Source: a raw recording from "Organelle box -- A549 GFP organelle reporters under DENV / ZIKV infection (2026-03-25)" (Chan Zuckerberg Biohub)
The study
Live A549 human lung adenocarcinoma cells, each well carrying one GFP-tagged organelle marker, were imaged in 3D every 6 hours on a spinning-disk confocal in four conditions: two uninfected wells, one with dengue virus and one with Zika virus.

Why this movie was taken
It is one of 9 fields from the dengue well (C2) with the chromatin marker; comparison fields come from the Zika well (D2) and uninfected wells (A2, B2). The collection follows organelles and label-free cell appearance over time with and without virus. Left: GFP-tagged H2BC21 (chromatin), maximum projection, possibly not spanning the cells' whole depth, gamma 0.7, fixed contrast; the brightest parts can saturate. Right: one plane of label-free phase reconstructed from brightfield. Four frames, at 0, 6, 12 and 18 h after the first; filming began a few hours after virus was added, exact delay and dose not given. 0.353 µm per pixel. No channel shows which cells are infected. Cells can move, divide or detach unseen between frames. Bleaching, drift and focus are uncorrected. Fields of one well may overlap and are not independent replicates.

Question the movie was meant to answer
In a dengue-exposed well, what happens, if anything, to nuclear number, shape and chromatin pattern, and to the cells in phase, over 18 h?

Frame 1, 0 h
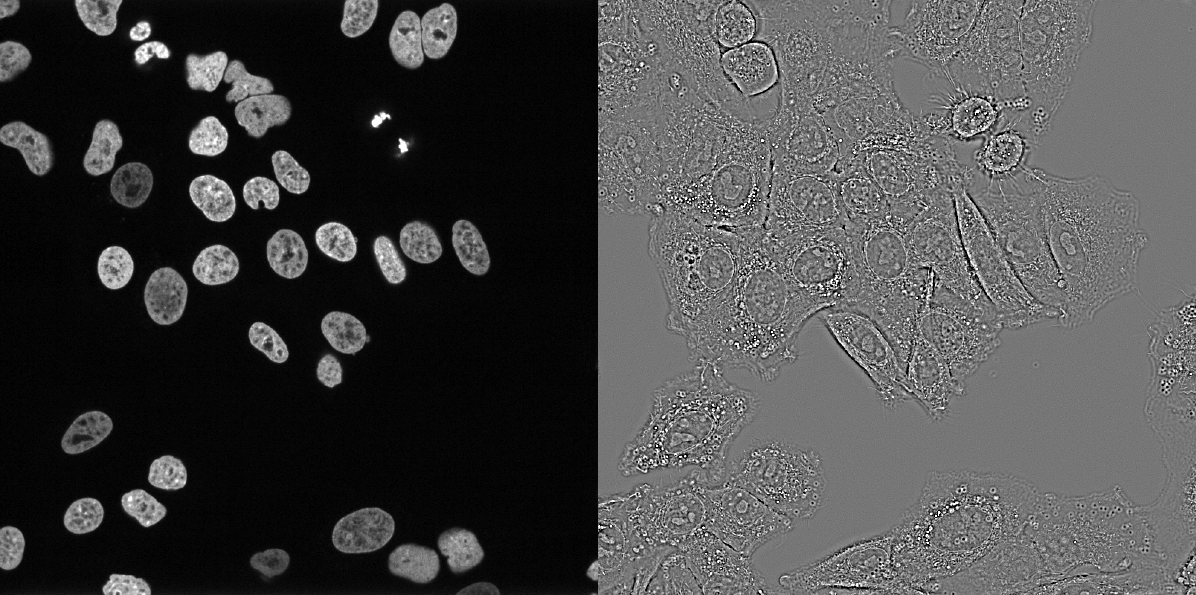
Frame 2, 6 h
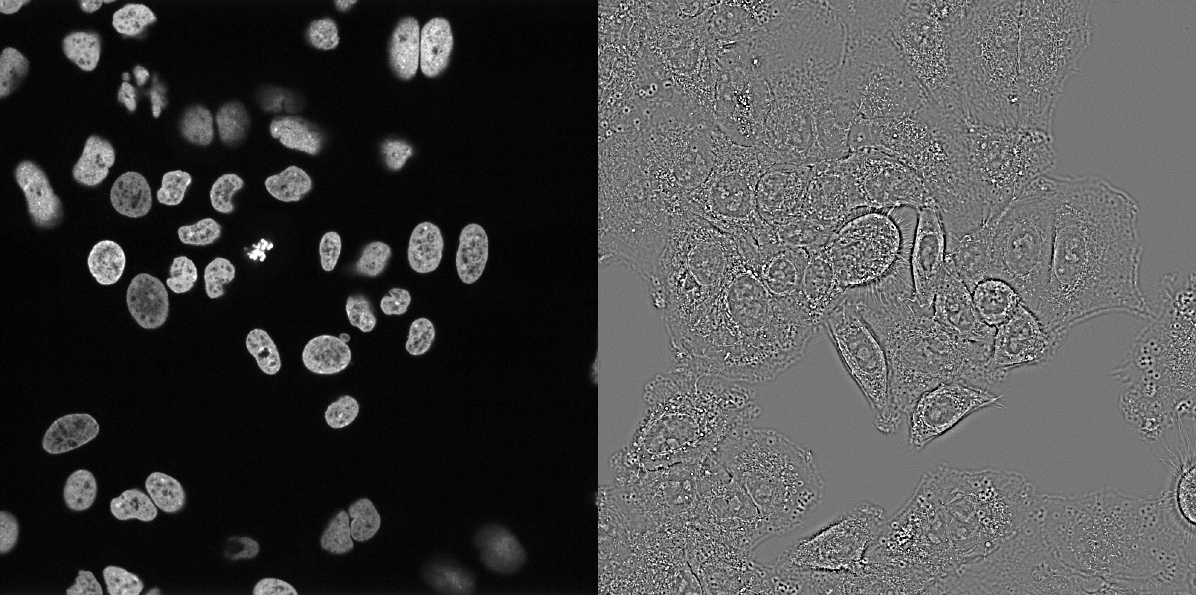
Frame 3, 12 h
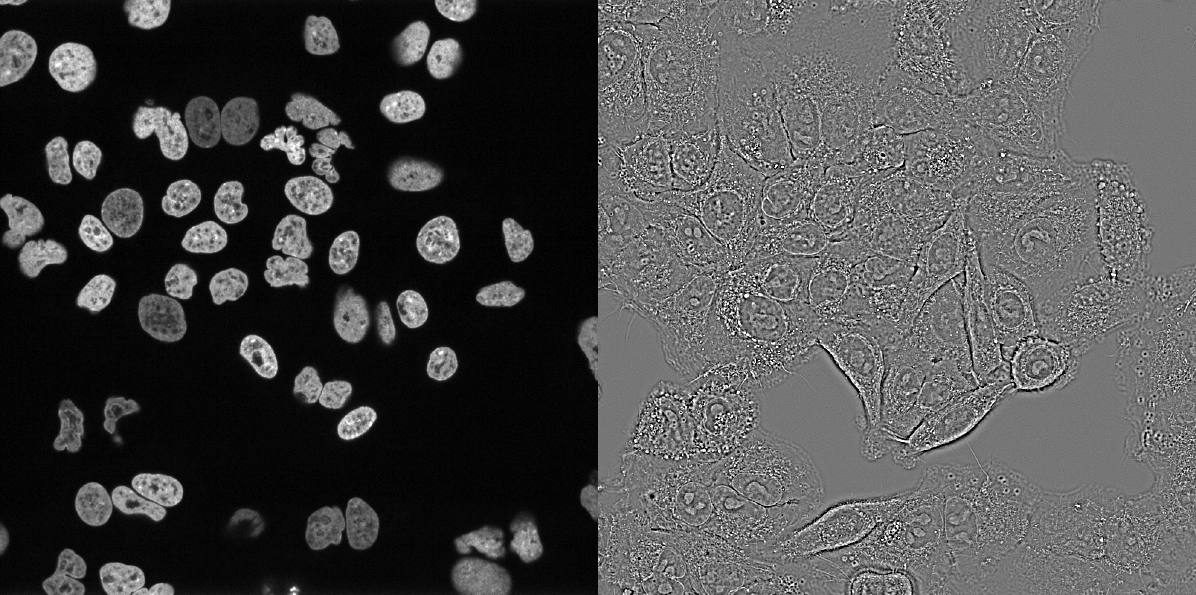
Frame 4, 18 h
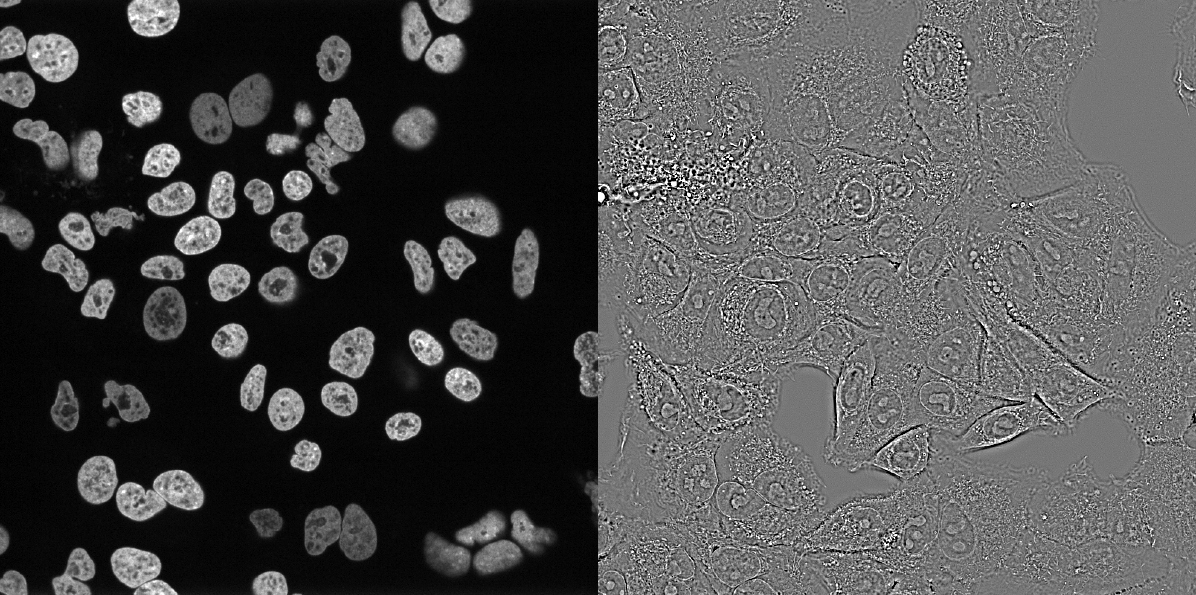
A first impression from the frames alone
The only clear death may be linked to a division: a pale nucleus gains signal, then a crumpled half-sized nucleus and debris appear. The pale round nucleus keeps its place from 0 to 12 h, and the earlier measurement has its H2B-GFP about doubling, which S phase could explain. At 18 h its site holds a creased nucleus with a tail, about half the area and somewhat over half the signal, beside granular debris and scattered faint H2B-GFP specks. A parent that replicated, divided, lost one daughter and left a damaged sister would explain the rise, the halving and the adjacent debris together. The crumpled nucleus is not hypercondensed and no bright apoptotic bodies are seen, so lytic death or mitotic failure fits at least as well as classical apoptosis. The link is inference; the gap is 6 h.

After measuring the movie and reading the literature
Crumpled nucleus beside debris: link not shown
In one cell of a dengue-exposed well a pale nucleus gains signal and is then replaced by a crumpled, smaller one about 20 micrometres from fresh cell debris, but a division was never seen, the cell around the crumpled nucleus looks intact, and nothing shows that the debris is its lost sister.

Tests the claim needs could not be run: no mitosis was caught in the 6 h gap, and there is no z-stack, membrane dye, caspase reporter or infection marker. What follows is one event.

The visible pieces are mostly there. A pale nucleus keeps its place from 0 to 12 h while its projected H2B-GFP doubles (220, 386, 446); tracked neighbours change by a median of 1.05 and 1.10. S phase is a fair inference, not a DNA measurement. At 18 h its linked successor is a crumpled nucleus with 0.55 of the area and 0.61 of the signal. New debris with faint specks lies about 20 um away.

The link between them is not shown. Phase puts the crumpled nucleus in a rounded, apparently intact cell. The specks carry only 8-14% of the signal lost, and their sum is matched in 236 of 3091 same-size windows. The debris covers a different pair of nuclei, which persist, and reaches the image edge; nearby nuclei all have plausible successors. Chromatin could still be outside the projected depth or washed away, so a lysed sister is possible (12%), but an outside or uncounted cell is likelier.

A recent division remains the best reading of the nucleus (60%). Two traced divisions, one in an uninfected well and one in this movie, gave crumpled daughters that were rounder 6 h later. The signal halving cannot separate one daughter from a failed division: single daughters read 0.26-0.72 of the parent and two together read 0.62. Maximum projection undercounts compact or folded chromatin and may create part of the halving.

Evidence against this reading must be stated. The uninfected daughters were smaller and more compact than this nucleus. In a census of strongly misshapen nuclei, 19 were not mitotic chromosomes; only 2 or 3 had a visible recent division, and several stayed misshapen for 6 h or more. All 19 were in virus-exposed fields (about 690 objects) and none among 241 uninfected objects. That leaves interphase damage, viral or not, open at 40%. It does not show a viral effect: nuclei are counted repeatedly, one field supplies 9, and wells are few.

No other crumpled nucleus with adjacent debris was seen in 5 further movies. The record has no paper. The nearest work, PMC5180086, already reports abnormal mitosis and death of progeny in Zika-infected neural progenitors, from at least 500 mitoses per condition. Only virus and cell type would be new here, on one unresolved event. Score low.

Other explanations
For the nucleus (sums to 100% with sub-cases): recent mitosis 60%, split into the following.
1. First reader's link, sister lysed into this debris: 12%. For: signal rise, no sure sister, debris 20 um away. Against: specks hold 8-14% of the missing signal; debris lies over other cells and reaches the edge; the surviving cell looks intact. Chromatin outside the projection, under nuclei or washed away keeps it open.
2. Sister alive but unlocated: 23%. For: a lobe at (30,129) has 219 units, and 219+270=489, near 446; nuclei there are defocused. Against: about 40 um away with other nuclei between.
3. Failed division, no sister: 15%. For: lobes, tail. The 0.61 signal does not exclude it: both uninfected sisters together read 0.62 just after division.
4. Sister dead or detached elsewhere: 10%.
No recent mitosis 40%: interphase deformation or damage, including by virus. For: persistent misshapen nuclei without visible division; all 19 non-mitotic ones are in virus-exposed fields (19 of about 690 objects: 5, 9, 2 dengue, 3 Zika) and 0 of 241 in uninfected. Against reading this as viral: repeated counts of the same nuclei, one field gives 9, few wells, denser dengue fields, infection unknown.
For the debris: outside or uncounted cell 50%; one of the covered pair dying 20% (nuclei blurred, but both keep successors: 394 to 255, 427 to 428); sister 12%; unknown 18%.

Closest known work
- PMC5180086 (opened at passages), nearest: live H2B-mCherry imaging of Zika-infected human neural progenitors every 10 min, at least 500 mitoses per condition, with lagging chromosomes, micronuclei, multipolar division and death of progeny; the Fig. 6 caption describes loss of one progeny and death in interphase. Same: the proposed event, division then progeny loss, in flavivirus-exposed cells. Differs: Zika, neural progenitors, infected cultures with controls, resolved timing. Left as new: only the virus and cell type, on one unresolved event.
- PMC9093132 (opened at passages): Zika causes multilobed nuclei, micronuclei and bridges in neural progenitors, less in U-2 OS, Vero and HEK293. Similar shapes; fixed, antigen-stained cells.
- PMC10308086 (opened at passages): nuclei of rounded cells have folded, wrinkled lamina that smooths on spreading, which fits a crumpled nucleus in a rounded cell; it also describes rounded nuclear morphologies soon after mitosis, which does not favour crumpling. No virus.
- PMC10754076 (opened at passages): flavivirus perinuclear replication compartments; the passages returned do not describe crumpled nuclei.
- PMC7502055 (abstract only): fates of micronucleated HeLa H2B-GFP cells after etoposide.

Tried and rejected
- Half signal as proof of one daughter: rejected; traced single daughters read 0.26-0.72 of the parent, both together can read 0.62.
- Speck total as proof of released chromatin: rejected; about 8% of ordinary windows match it, many probably from blurred nuclei.
- My own stronger claim that crumpling marks recent mitosis: weakened by the census, which shows persistent misshapen nuclei.
- My claim that such shapes are equally present without virus: not upheld; 0 of 241 uninfected non-mitotic objects met the threshold, against 19 of about 690 exposed. Not taken as a viral effect either, since objects repeat, fields and wells are few, and density differs.
- Hole-sensitive solidity flagged ordinary pale nuclei; repeated with holes filled.
- Phase RMS as debris detector: intact-looking granular rounded cells in uninfected1_6 reach 83, so debris was judged by eye.
- Phase registration failed between frames 3 and 4; GFP registration used.
- Projection: a maximum projection of limited depth can lower the signal and area of a folded or tilted nucleus, hide a sister or specks, and place debris and nuclei from different heights together. It can make part of the apparent halving and adjacency; it is unlikely to make the folded outline, which phase partly matches. Six-hour sampling could hide an identity change.

